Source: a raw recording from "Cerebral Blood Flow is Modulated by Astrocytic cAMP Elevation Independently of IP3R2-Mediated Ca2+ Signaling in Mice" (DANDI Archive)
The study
The authors ask whether a rise in cAMP in the astrocytes that wrap brain vessels changes vessel diameter in mice, and whether this needs calcium release through IP3R2. bPAC, a bacterial enzyme that makes cAMP under blue light, is expressed in cortical astrocytes by AAV. IP3R2 knockouts are among the comparisons.

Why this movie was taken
It is one of many recordings of astrocyte cAMP in wild-type and knockout mice, not chosen for what it shows. This is an awake IP3R2 wild-type male, 18 weeks, with bPAC; somatosensory cortex is seen from above with a one-photon macroscope. Left: fluorescence of astrocytic Pink Flamindo (brighter when cAMP rises); vessels are dark and single cells are not resolved. Right: smoothed change from the first 18 s (mid-grey none, white brighter, black dimmer; ±12%). Blue light is on from 18.9 to 19.9 s; the even flash then is light leaking into the camera. The clip runs 0 to 119.2 s, 150 frames about 0.8 s apart, each averaging 4 raw frames; it is an excerpt of a longer recording. Motion and bleaching are uncorrected; blood volume, movement and bleaching also change brightness. Scale not recorded.

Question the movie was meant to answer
Does astrocyte cAMP signal, or the appearance of the vessels, change after the blue-light pulse, and if so when and where?

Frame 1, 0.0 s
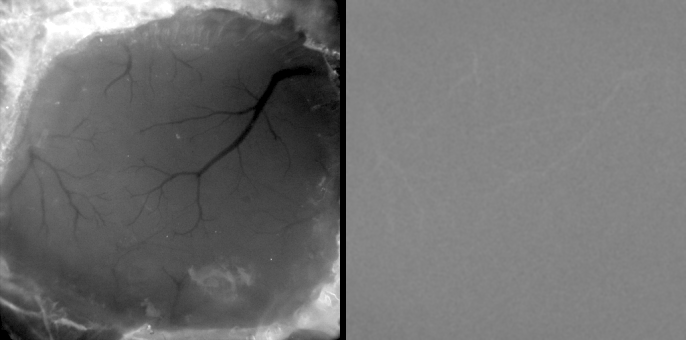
Astrocytes tile the somatosensory cortex seen here, and their endfeet wrap the arterioles, capillaries and venules, placing them between neurons and the vessel wall. Astrocytes normally make cAMP when transmitters such as noradrenaline act on Gs-coupled receptors, and phosphodiesterases break it down. Here bPAC will bypass the receptors and convert the astrocytes' ATP to cAMP under blue light. The study asks whether that rise changes vessel diameter, and whether calcium release through IP3R2, intact in this wild-type mouse, is required.

Pink Flamindo gives the diffuse glow between vessels, the pooled signal of many astrocytes and their fine processes. The pial vessels branch across it as dark trees because blood carries no sensor and haemoglobin absorbs light; the thickest trunk is probably a vein, though this image cannot confirm it.

The cortex is at rest, almost 19 s before the pulse. Astrocyte cAMP shows no regional departure from its pre-stimulus average, as the change map is nearly uniform mid-grey. Only the main vessels stand out, very slightly brighter than their baseline mean, which could reflect a little less blood in them at this moment or a small movement of the awake animal. Such vascular fluctuation is the background against which any response must be judged.

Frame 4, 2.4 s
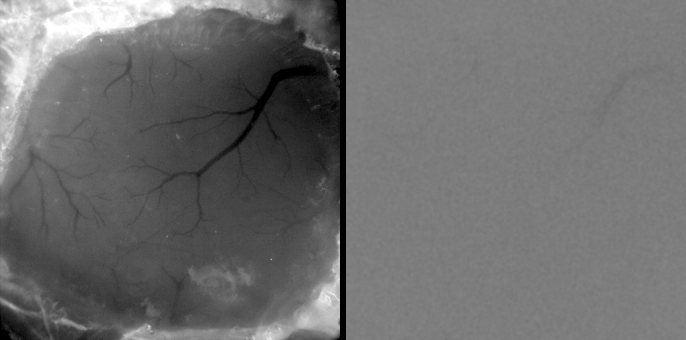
The blood vessels fluctuate on their own at rest while astrocyte cAMP shows no local signal. Within about 1.6 s the vessel trees pass from slightly brighter than their baseline to slightly darker, and by 2.4 s the darkening is already fading from the branches and remains mainly in the thick trunk. A small, brief rise in the blood they hold would do this, since more haemoglobin absorbs more light. Spontaneous changes in vessel tone and blood volume are common in awake cortex. The vessels keep their positions, so a sideways movement is unlikely, though a focus shift is possible, and no change in vessel width can be made out.

The tissue between vessels dims faintly and evenly, mostly in a single step of about 1% as the vessels darken. A drop in astrocyte cAMP is not needed to explain this: slightly more blood throughout the cortex would do as well, whereas bleaching is too gradual to make such a step. Because bPAC has had no blue light, vessel changes this small and short cannot later count as a response to the pulse.

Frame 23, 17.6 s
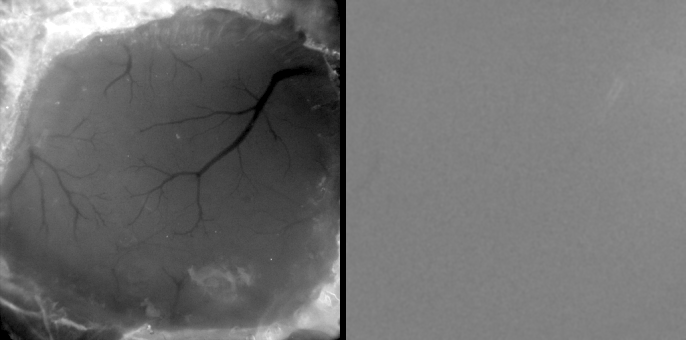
The cortex is still at rest before the pulse, and its vessels produce one more spontaneous fluctuation, larger than the first. The faint darkening of the main trunk fades over several seconds. At 15.2 s the trunk and its branches are brighter than baseline, with some brightening in the tissue around the trunk, and by 17.6 s only short streaks along the trunk remain. Less blood in these vessels, or blood that absorbs less because its oxygenation changed, could do this, as could a brief movement or focus shift. No change in vessel width is clear.

The tissue ends very slightly brighter, most visibly beside the trunk. Arousal releases noradrenaline, which can raise astrocyte cAMP, but the vessel pattern at 15.2 s makes blood or movement at least as likely. bPAC has had no blue light, so a response to the pulse must outlast or exceed these few-second vessel swings, or take a different spatial form.

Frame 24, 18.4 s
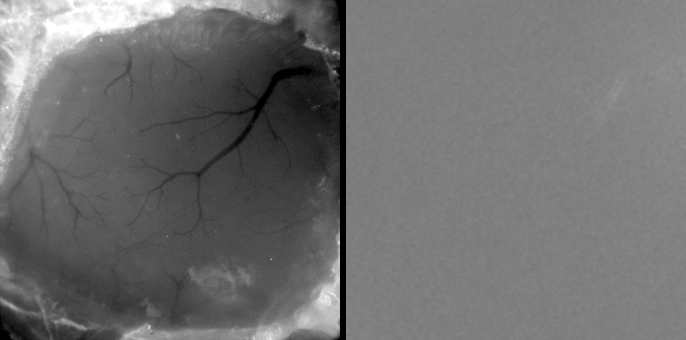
The cortex has settled into its last moment of rest before the pulse. Astrocyte cAMP shows no regional change from baseline: the tissue between vessels stays an almost uniform mid-grey, and no blue-light flash is visible yet, so whatever bPAC does starts from a quiet state.

The one local feature left is in the thick trunk, where the faint bright streaks seen at 17.6 s persist, little changed. They form a close pair running along the vessel, perhaps its two margins. A purely sideways shift would tend to brighten one margin and darken the other, so a slightly narrower trunk or less blood in it is a reasonable guess, although a small focus change could do the same. The streaks are too faint to establish a change in diameter, and because they precede the light they cannot be attributed to bPAC.

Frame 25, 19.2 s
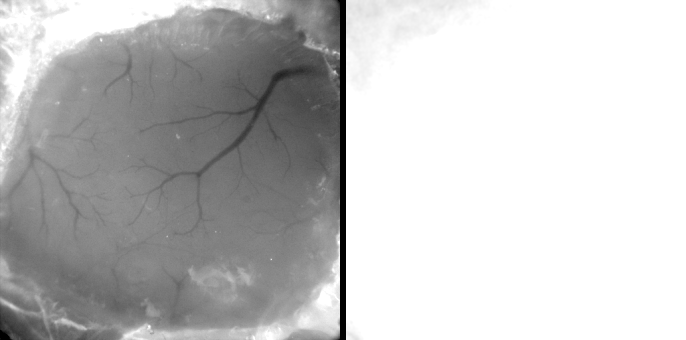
The blue pulse has begun, so astrocyte bPAC is now probably being activated: its flavin-binding domain absorbs the light and switches on the attached cyclase, which converts ATP to cAMP. How much cAMP the astrocytes have made cannot be read yet, because stray blue light floods the camera. The cortex brightens everywhere within one frame and drives the change map to its white limit. The dark vessels, which hold no Pink Flamindo, brighten too, and the rise is proportionally smallest over the already bright margin of the window. Added light fits both features (camera saturation may also limit the margin), whereas a sensor response confined to astrocytes would not.

The vessels keep their positions and branching, with no evident change in width. Their lower contrast comes from the added light and does not indicate less blood. Any astrocyte or vascular response has to be judged once the light is off.

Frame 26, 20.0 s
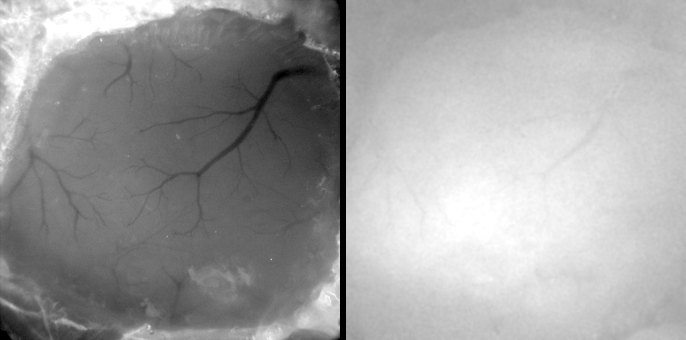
Astrocyte bPAC has now had nearly its full second of blue light, so cAMP is probably rising in these cells, but this frame cannot yet separate that rise from the pulse itself. Its averaging window probably still includes the last of the flash. The whole field stays above baseline, even over the margin outside the cortex, where astrocytes cannot be the source.

The leftover brightening is not uniform. It peaks in the tissue between the left vessel tree and the lower branches of the main trunk, and fades gradually outward. The trunk and some left branches brighten less than the tissue beside them, whereas evenly added light would raise dark vessels proportionally more. Pink Flamindo responding to cAMP around the vessels could do this, but so could patterned blue illumination, direct photoactivation of the sensor, or slightly more blood in those vessels.

No vessel visibly changes width. Astrocyte cAMP would be better supported if the tissue signal persists or grows in the dark.

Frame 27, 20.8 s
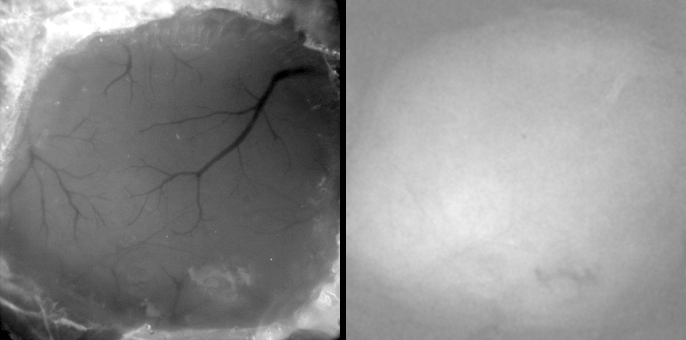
Astrocyte cAMP is now a stronger candidate for the remaining brightening, because the cortex stays well above baseline after the blue light has gone off. The signal falls everywhere from 20.0 s, but the margin outside the cortex falls closer to baseline while the tissue keeps its peak between the left vessel tree and the lower trunk branches. The fall therefore probably reflects mainly the loss of stray light, and says little about cAMP breakdown.

The pale patch low in the window brightens less than the cortex around it, as expected if much of its glow is not from Pink Flamindo. The trunk no longer lags behind its neighbouring tissue, which weakens the idea that it had gained blood, and no vessel visibly changes width.

Lingering photoactivation remains a rival: blue light transiently brightens some related mApple-based red sensors. It should fade in the dark, whereas ongoing bPAC activity could sustain or raise the signal.

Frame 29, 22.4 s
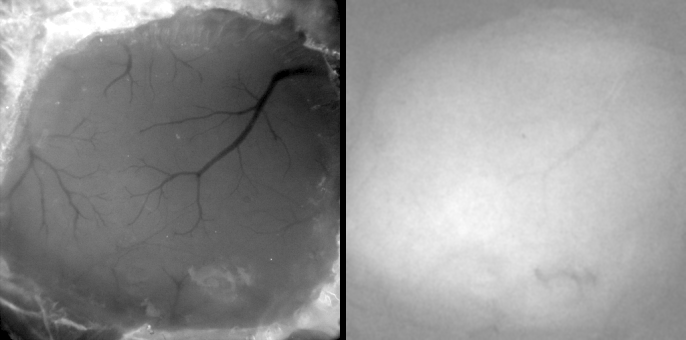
Astrocyte cAMP is now the most likely source of the brightening, because the signal persists and even grows a little in the dark. From 20.8 s to 22.4 s the cortex between the vessels brightens step by step, at its peak from about 9.7 to 10.8% above baseline, still strongest between the left vessel tree and the lower trunk branches, while the margin outside the cortex stays near baseline. The rise is hardly larger than the tissue's own swings at rest, so persistence is the stronger argument: in related mApple-based sensors photoactivation fades within hundreds of milliseconds (PMC11095934), and blue light alone changed Pink Flamindo little in cultured cells (PMC5544736). bPAC's cyclase activity, by contrast, decays with a time constant of about 10 s in the dark (PMC8522238), so astrocytes are probably still making cAMP faster than phosphodiesterases clear it. The broad gradient probably reflects where blue light and bPAC or sensor expression are strongest.

The lower trunk and its first branches now lag slightly behind the tissue, and the bright streaks higher in the trunk fade. Slightly more blood in the trunk could do this, but the effect is no larger than the resting swings, and no vessel visibly widens. More blood would dim the tissue, so it cannot easily explain the broad rise.

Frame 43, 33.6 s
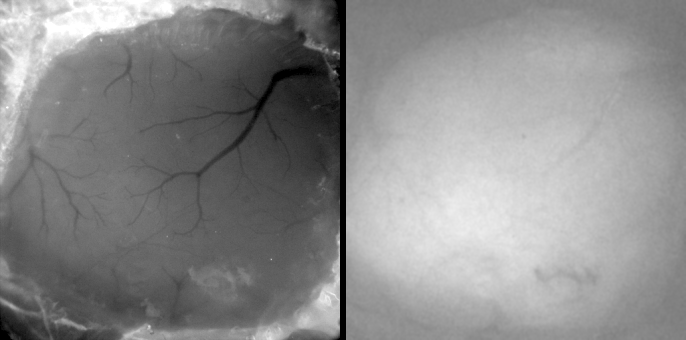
Astrocyte cAMP appears to hold near its peak for several seconds and then slowly begins to fall. The tissue stays bright through about 28 s, highest at 27.2 s when the centre is about 11.5% above baseline, and is dimmer by 33.6 s, most clearly toward the upper and right edges, while the centre between the left vessel tree and the lower trunk branches remains well above baseline. Phosphodiesterases are probably starting to outpace bPAC, whose activity decays with a time constant of about 10 s in the dark (PMC8522238). The centre may last longest because more cAMP was made there. Part of the fall need not be cAMP, since the margin outside the cortex also dims slightly, as with bleaching or more blood in the tissue.

The vessels make a two-phase swing. The brain shifts very slightly sideways at 24.8 s, the trunk, its side branch and the upper-left vessel brighten from 25.6 to 27.2 s, and at 28.8 s the trunk and the left tree are darker than the tissue around them, easing afterwards to a slight lag in the trunk. The mouse probably moved; a brief loss of blood and then an excess would fit, since small body movements drive much of the spontaneous blood signal in awake cortex (PMC8802326). No vessel visibly changes width, so no response to bPAC is established.

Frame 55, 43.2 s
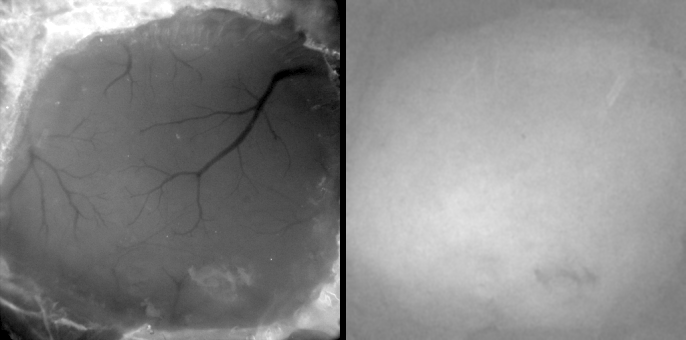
Astrocyte cAMP is probably still falling, slowly and unevenly. The centre, between the left vessel tree and the lower trunk branches, brightens a little at 35.2 s and then fades gradually through 43.2 s, with the upper cortex closer to baseline throughout. The brief rise is small enough to be blood or movement, so it does not show renewed cAMP synthesis. The bright region does not travel, which fits cAMP being made and cleared within the same astrocytes, with no sign of a wave passing between them. More than 23 s after the light, bPAC has probably largely switched off. The slow decay would then reflect phosphodiesterase clearance and cAMP unbinding from the sensor, with bleaching adding to the fall.

The lower trunk's slight lag fades, and paired bright streaks return along the upper trunk by 43.2 s, much as before the pulse. Left branches darken faintly at 41.6 s, but this has gone by 43.2 s. These brief swings, without a visible width change, still establish no vascular response.

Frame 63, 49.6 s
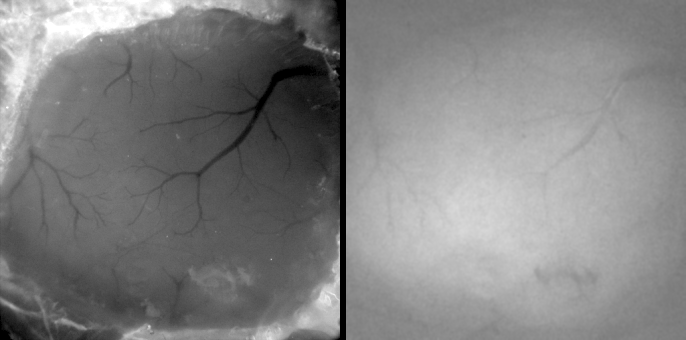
Astrocyte cAMP probably remains elevated about 30 s after the pulse. The centre, between the left vessel tree and the lower trunk branches, holds at roughly 9 to 9.5% above baseline through 47.2 s and then loses nearly two points by 49.6 s. That drop is shared by the whole cortex and, less strongly, by the margin outside it, so much of it is probably blood or movement and not phosphodiesterase clearance.

The vessels fluctuate more strongly. The trunk and its branches brighten at 44.0 s, partly fade, brighten again at 46.4 s, then reverse: by 48.8 s the trunk and left tree are darker than the tissue around them. The brain shifts slightly sideways at 42.4 to 43.2 s and again at 44.8 to 45.6 s, just before each brightening, so the mouse probably moved. The shifts are far smaller than a vessel's width and have ended by 48.0 s, so displacement alone does not explain the later darkening of separate trees. The tissue, especially in the upper right, dims as the vessels darken, which favours more blood, as expected after movement or arousal: locomotion dilates cortical arteries in awake mice (PMC7556878).

The darkening is already easing in places by 49.6 s. No widening is clear, and neither its timing nor its pattern ties it to bPAC.

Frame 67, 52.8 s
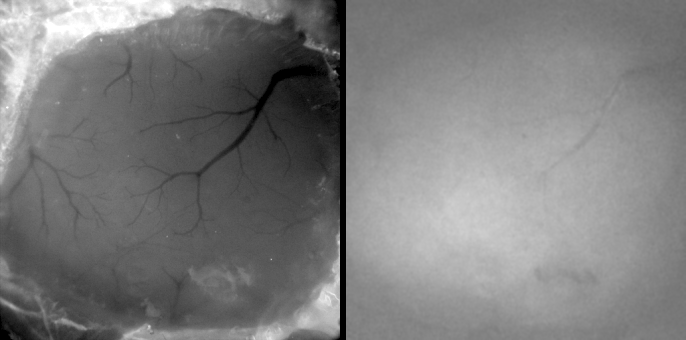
Astrocyte cAMP probably stays elevated and declines only slowly. The tissue between the left vessel tree and the lower trunk branches remains well above baseline more than 30 s after the pulse, though the cortex is slightly dimmer by 52.8 s. The dimming coincides partly with renewed darkening of the trunk, so blood or bleaching could account for some of it.

The vessels finish one swing and begin a smaller one. Their darkening fades through 50.4 s and is almost gone by 51.2 s, then the lower trunk darkens again from 52.0 to 52.8 s, with faint involvement of its branches. The left tree barely takes part this time, which makes a shift of the whole brain less likely and a little more blood, or a change in its oxygenation, in the trunk more plausible. The thick trunk would also show a small common change best. Paired bright streaks persist along its upper part, and no vessel visibly widens. A reversal within about 2 s resembles the resting swings more than a sustained response to bPAC.

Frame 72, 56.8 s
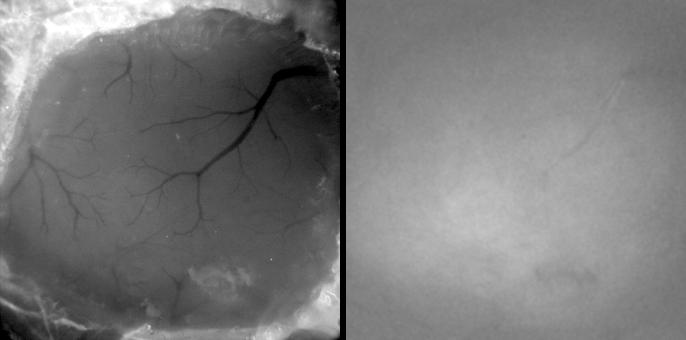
Astrocyte cAMP probably remains above its starting level about 37 s after the pulse, while the signal loses a little more ground. The tissue between the left vessel tree and the lower trunk branches holds nearly steady through 55.2 s, then it and the surrounding cortex dim slightly by 56.0 to 56.8 s. Phosphodiesterase clearance should give a smooth decline, so blood or bleaching probably contributes to this small step, which arrives as the vessels darken again. The bright region still keeps its place, with no sign of spread between astrocytes.

The trunk completes another short swing. Its darkening is gone by 53.6 s and returns weakly along the lower trunk from 56.0 s, with a faint trace in the left branches at 56.0 s that has largely gone by 56.8 s. Repeated swings lasting a few seconds fit spontaneous changes in blood volume, or slight movement, better than a sustained bPAC effect. Bright streaks persist along the upper trunk, but no vessel visibly changes width.

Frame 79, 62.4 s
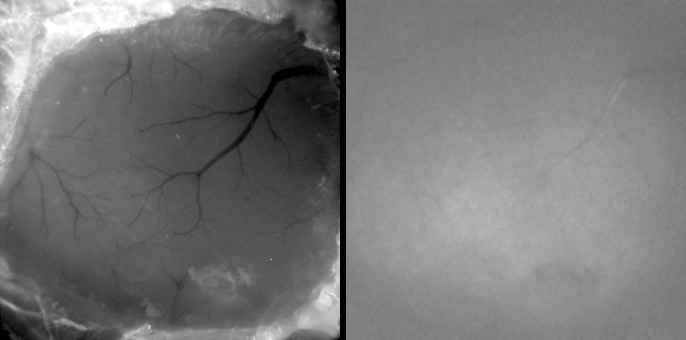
Astrocyte cAMP is probably still being cleared, more than 42 s after the pulse. The tissue between the left vessel tree and the lower trunk branches recovers slightly at 57.6 s as the trunk's darkening lifts, which supports a blood or movement contribution to the preceding dip. It then dims gradually through 62.4 s to about 4.4% above baseline, less than half its peak. The elevated area shrinks toward much the same centre, as expected if cells that made less cAMP return to baseline first. The upper cortex is now close to baseline or perhaps just below it; bleaching or blood could lower the whole signal, so the fall does not measure phosphodiesterase activity alone.

The lower trunk shows little contrast from 57.6 to 60.8 s, then darkens faintly by 61.6 to 62.4 s, with a trace in its side branch. This is another small swing like those at rest. Beneath these swings the lower trunk has become about 3% narrower than before the light, a change too small to see by eye. It developed slowly and other small branches share little of it, so a general loss of focus is unlikely; slow vasomotion or falling venous filling could do it as well as bPAC. The paired streaks along the upper trunk persist, and no vessel visibly changes width.

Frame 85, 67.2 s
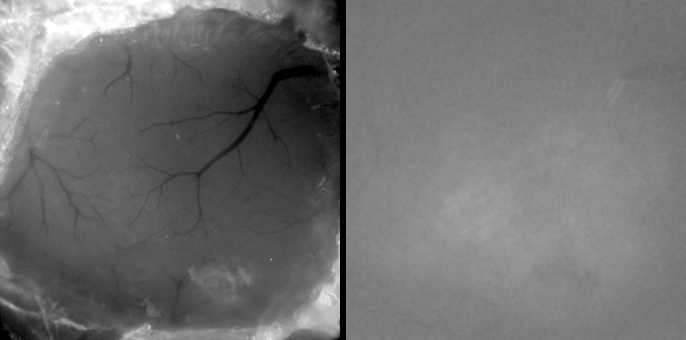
Astrocyte cAMP probably continues to fall toward its resting level, about 47 s after the pulse. The tissue between the left vessel tree and the lower trunk branches holds nearly steady through 64.0 s, then dims unevenly to 67.2 s, where it is only about 2.5% above baseline. The pale patch low in the window also stands out less from the cortex around it. A uniform loss of brightness would largely preserve that contrast, so its fading supports a real decline in the astrocyte signal. The last step, from 66.4 to 67.2 s, dims the cortex by half to one percent within one frame and leaves the upper cortex at or slightly below baseline, while the margin outside hardly changes. That is too abrupt for phosphodiesterase clearance or bleaching alone, so slightly more blood in the tissue probably adds to it.

The lower trunk's darkening is gone by 63.2 s. The upper trunk brightens at 64.0 to 64.8 s, then returns to faint paired streaks, another few-second swing without a visible change in vessel width. The lower trunk stays about 3% narrower than before the light.

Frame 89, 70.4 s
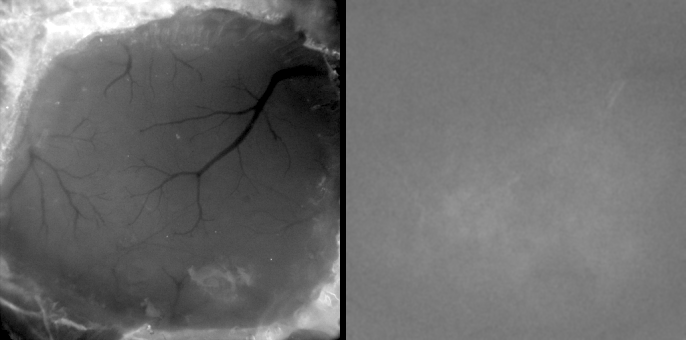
Astrocyte cAMP is probably nearing its resting level about 50 s after the pulse. The tissue between the left vessel tree and the lower trunk branches holds roughly steady through 68.8 s, then dims by 70.4 s to only slightly above baseline, still in the same place. The upper cortex is now just below baseline, which bleaching or more blood could produce without astrocyte cAMP falling below rest.

The trunk brightens along much of its length at 68.0 s, narrows to faint streaks by 69.6 s, and by 70.4 s keeps only its upper pair. At 70.4 s short segments of a left branch and a lower trunk branch also look slightly brighter than the tissue around them. Unlike several earlier dips, this one comes without the surface vessels darkening, so extra blood in them is a poor explanation; cAMP clearance, bleaching or capillary blood remain possible. The trunk's brightening lasts about as long as the resting swings, and no vessel visibly changes width.

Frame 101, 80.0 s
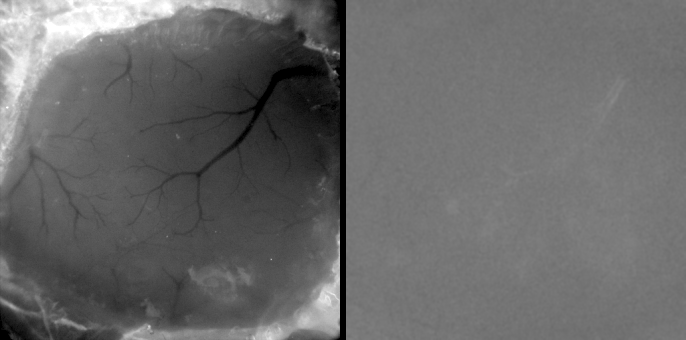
Astrocyte cAMP has probably come close to its resting level about 60 s after the pulse. The tissue between the left vessel tree and the lower trunk branches fades until, by 80.0 s, only a small faint patch stands out, still within the original peak. That loss of local contrast supports cAMP clearance. The final whole-field drop, to slightly below baseline between 78.4 and 80.0 s, is too fast and even for phosphodiesterases alone, and does not show cAMP falling below rest.

The vessels swing more widely than in the preceding seconds. The trunk and its branches brighten sharply at 74.4 s, partly fade, then brighten most at 78.4 s, together with the left tree and the upper-left vessel, before most of this is lost by 80.0 s. The brain does not shift sideways at either moment, so a brief, shared fall in blood volume that then reverses fits better than movement, since the tissue also dims as the vessels lose their brightness; a focus shift remains possible. The lower trunk is still some 3 to 4% narrower than before the light, too little to see. That change is slow and does not follow these swings, and its delay leaves its link to bPAC unproven.

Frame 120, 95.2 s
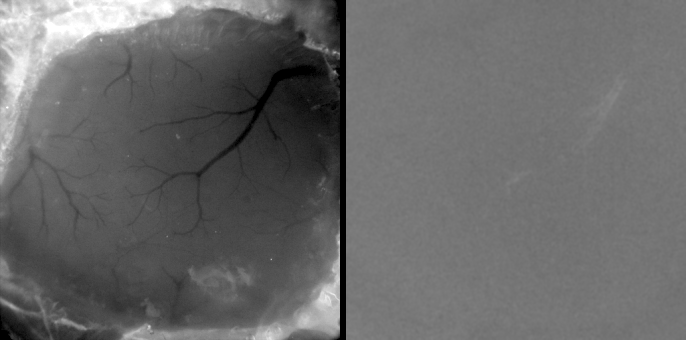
Astrocyte cAMP has probably returned close to rest about 75 s after the pulse, because the last faint patch at the centre of the original response fades into its surroundings after 82.4 s and does not return. The tissue as a whole ends just below baseline, which bleaching could explain.

The vessels meanwhile go through one of their strongest swings. The left tree and trunk brighten faintly at 82.4 s. By 84.8 s the trunk, its branches and the uppermost vessels are clearly brighter, along with the tissue, most of all around the upper trunk, and they peak at 85.6 s. This was where the bPAC response was weak, so renewed cAMP synthesis is a poor fit. The brain shifts slightly sideways at 84.8 to 85.6 s, so the mouse probably moved, and extra light, less blood or better-oxygenated blood could each contribute. The side branch and uppermost vessels still stand out at 88.0 s and the swing is nearly over at 88.8 s. The trunk and its branches brighten again, more weakly and without a shift, at 91.2 s, and by 95.2 s only streaks on the trunk and a short segment near its lower fork remain. No vessel visibly changes width, but the lower trunk, some 3 to 4% narrow through about 90 s, is regaining its width by the end.

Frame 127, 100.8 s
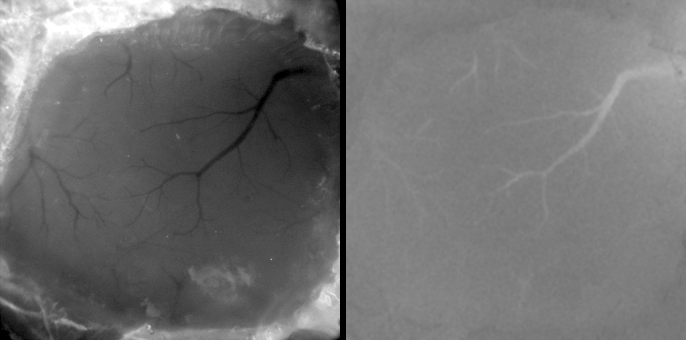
Astrocyte cAMP shows no sign of rising again about 80 s after the pulse. From 95.2 to 99.2 s the tissue stays just below baseline, while the trunk brightens weakly, most at 96.8 s, and fades back to paired streaks. Within the next 0.8 s the trunk and its branches brighten sharply, and by 100.8 s the uppermost vessels, the left tree and, more mildly, the whole cortex have joined.

The vessel lumens, which hold no sensor, gain most, along with the dim tissue at the trunk's outer end, whereas the original response centre does not stand out. Extra light reaching the camera would favour the darkest places in this way, probably because the mouse moved: the brain shifts slightly sideways from 100.0 s, as the vessels brighten, and dark specks appear near the trunk's outer end. Less blood, or better-oxygenated blood, could contribute. The lower trunk has recovered the width it had before the light, and no vessel visibly changes width during the swing, so neither a late bPAC effect nor constriction is established.

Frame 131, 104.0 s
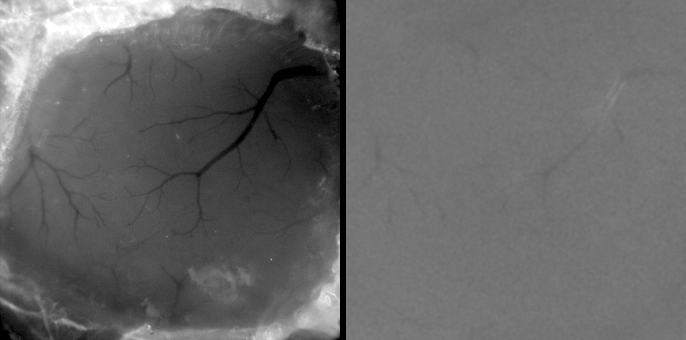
The vessels reverse their swing within about 3 s, while astrocyte cAMP shows no new rise: the tissue falls evenly back to slightly below baseline, and the original response centre never stands out.

The recovery seems to have two parts. The glow around the trunk's outer end and the dark specks there fade together, largely by 102.4 s, as expected if a movement was settling. The trunk and its side branch stay brighter than the tissue for longer, with the upper trunk the last to lose its brightness after 103.2 s. By 104.0 s the lower trunk, the left tree and part of the uppermost vessel are faintly darker than baseline. Blood refilling these vessels, with a slight overshoot, could explain this later part, perhaps after the mouse moved, although a residual light or focus change is not excluded.

The upper trunk keeps its paired bright streaks, but no vessel visibly changes width. So rapid a reversal, over 80 s after the pulse, does not suggest a bPAC effect.

